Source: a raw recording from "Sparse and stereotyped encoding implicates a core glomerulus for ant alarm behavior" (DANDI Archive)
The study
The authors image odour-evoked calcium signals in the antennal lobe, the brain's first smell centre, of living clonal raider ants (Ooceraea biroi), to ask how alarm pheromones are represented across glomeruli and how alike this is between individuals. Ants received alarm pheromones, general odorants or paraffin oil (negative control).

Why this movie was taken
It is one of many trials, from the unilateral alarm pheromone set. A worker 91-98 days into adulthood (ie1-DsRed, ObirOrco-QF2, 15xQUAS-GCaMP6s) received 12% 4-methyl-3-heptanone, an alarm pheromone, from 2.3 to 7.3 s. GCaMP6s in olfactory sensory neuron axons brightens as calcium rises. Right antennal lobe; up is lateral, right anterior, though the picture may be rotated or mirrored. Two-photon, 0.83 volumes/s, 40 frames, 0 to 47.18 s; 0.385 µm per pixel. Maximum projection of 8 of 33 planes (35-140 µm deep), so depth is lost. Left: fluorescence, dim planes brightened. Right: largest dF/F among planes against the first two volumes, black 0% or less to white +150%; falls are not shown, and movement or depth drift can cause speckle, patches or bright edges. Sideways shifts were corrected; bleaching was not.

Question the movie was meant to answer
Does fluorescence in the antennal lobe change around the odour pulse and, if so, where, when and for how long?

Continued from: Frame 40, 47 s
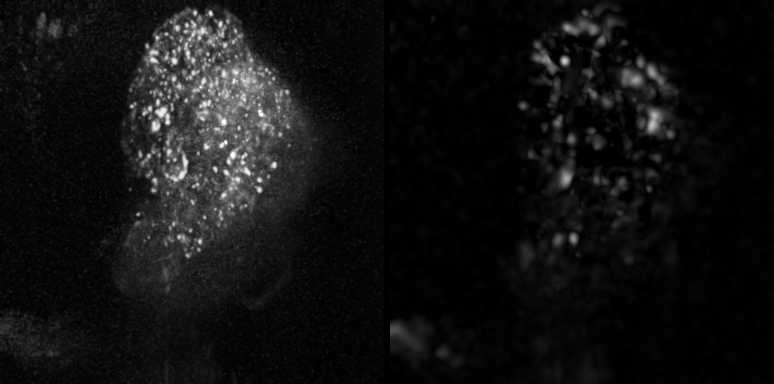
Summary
In the clonal raider ant, olfactory sensory neurons carry odour signals from the antenna to glomeruli in the antennal lobe, where axons sharing a receptor generally converge. GCaMP6s here reports calcium in those axons, so it shows sensory input and not the output of their partner neurons. The lobe was at rest at 0 s. At 2 s, as the 4-methyl-3-heptanone valve opened, a faint ring appeared. By 4 s it had become a strong shell, about 15 µm across, around a dimmer core in one glomerulus in the medial half of the main neuropil. The shell halved by 5 s and kept fading. From 6 s a rounded profile glowed about 7 µm further anterior, and by 10 s the shell's core had filled, before both faded to near baseline by 15 to 18 s. This could be one glomerulus seen at changing depth, or two neighbours. The brain also shifted repeatedly in depth, and the shell's lateral rim reappeared for single volumes when it did. These flashes probably came from movement, while several lasting patches elsewhere stayed unexplained.

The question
Partly. Fluorescence did change around the odour pulse, with one convincing site, which may hold one glomerulus or two. The shell was faint at 2 s, when odour had barely arrived, and brightest at 4 s, when its lateral rim averaged about +98%. That rim was near +55% at 5 s and +24% at 6 s. The core peaked near +50% at about 10 s, and the anterior profile held +20 to 24% from 6 to 10 s, then fell to about +3% by 18 s. The response therefore lasted roughly 10 to 14 s, outliving the 5 s pulse. The amplitude is uncertain, because part of the rim reached the display ceiling and the brain shifted in depth at 4 s too. Later shifts raised the same rim by no more than about 40%, so movement alone probably does not explain the peak. In a second trial of the same ant and odour, the shell again lit within the pulse and the anterior profile followed, at the same places. But the shell also flashed as strongly in single volumes after 25 s, so one bright volume alone is not proof of input. Later patches, as at 18, 29 and 47 s, are poor evidence for odour input. Weaker inputs, for example a faint mid-lobe patch and one at the anterior margin that faded after the odour, are not excluded, nor are falls in calcium or glomeruli in unseen planes. Without a paraffin oil control, odour specificity cannot be shown.

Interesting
1. The responding glomerulus lit first as a shell around a dim core. Sensory terminals may occupy mainly its outer layer, as described in honeybees. I have low confidence, since the core itself filled by 10 s and, in the second trial of this ant, was bright from the start. A maximum projection during a depth shift could also draw a ring. Single-plane stacks and electron microscopy, or labelling sensory axons and projection neurons together, would test this.

2. The shell faded from 4 to 6 s while odour still flowed, as a profile just anterior to it appeared and outlasted the pulse. Two neighbouring glomeruli with fast and slow input could do this, with receptor adaptation or GABAergic feedback onto the terminals shaping the first; in *Drosophila*, GABA receptors on these terminals mediate such adaptation (PMC3226658). The same glomerulus sliding through the planes is the main alternative. I am moderately confident that the later signal is odour-linked, since it decayed smoothly and came back in a second trial, but not that it is a separate glomerulus. Denser planes with a calcium-insensitive reference label would decide, and antennal recordings and GABA receptor blockers would test the cause.

3. The brain shifted repeatedly, with the rod outside the lobe fading as haze spread, for example at 16, 24, 27 and 38 s. Muscle contraction or haemolymph pumping may drive this. I am fairly sure of the movement but not of its cause, or of any link to alarm. Filming muscles and heart during pheromone and paraffin oil trials would test both.

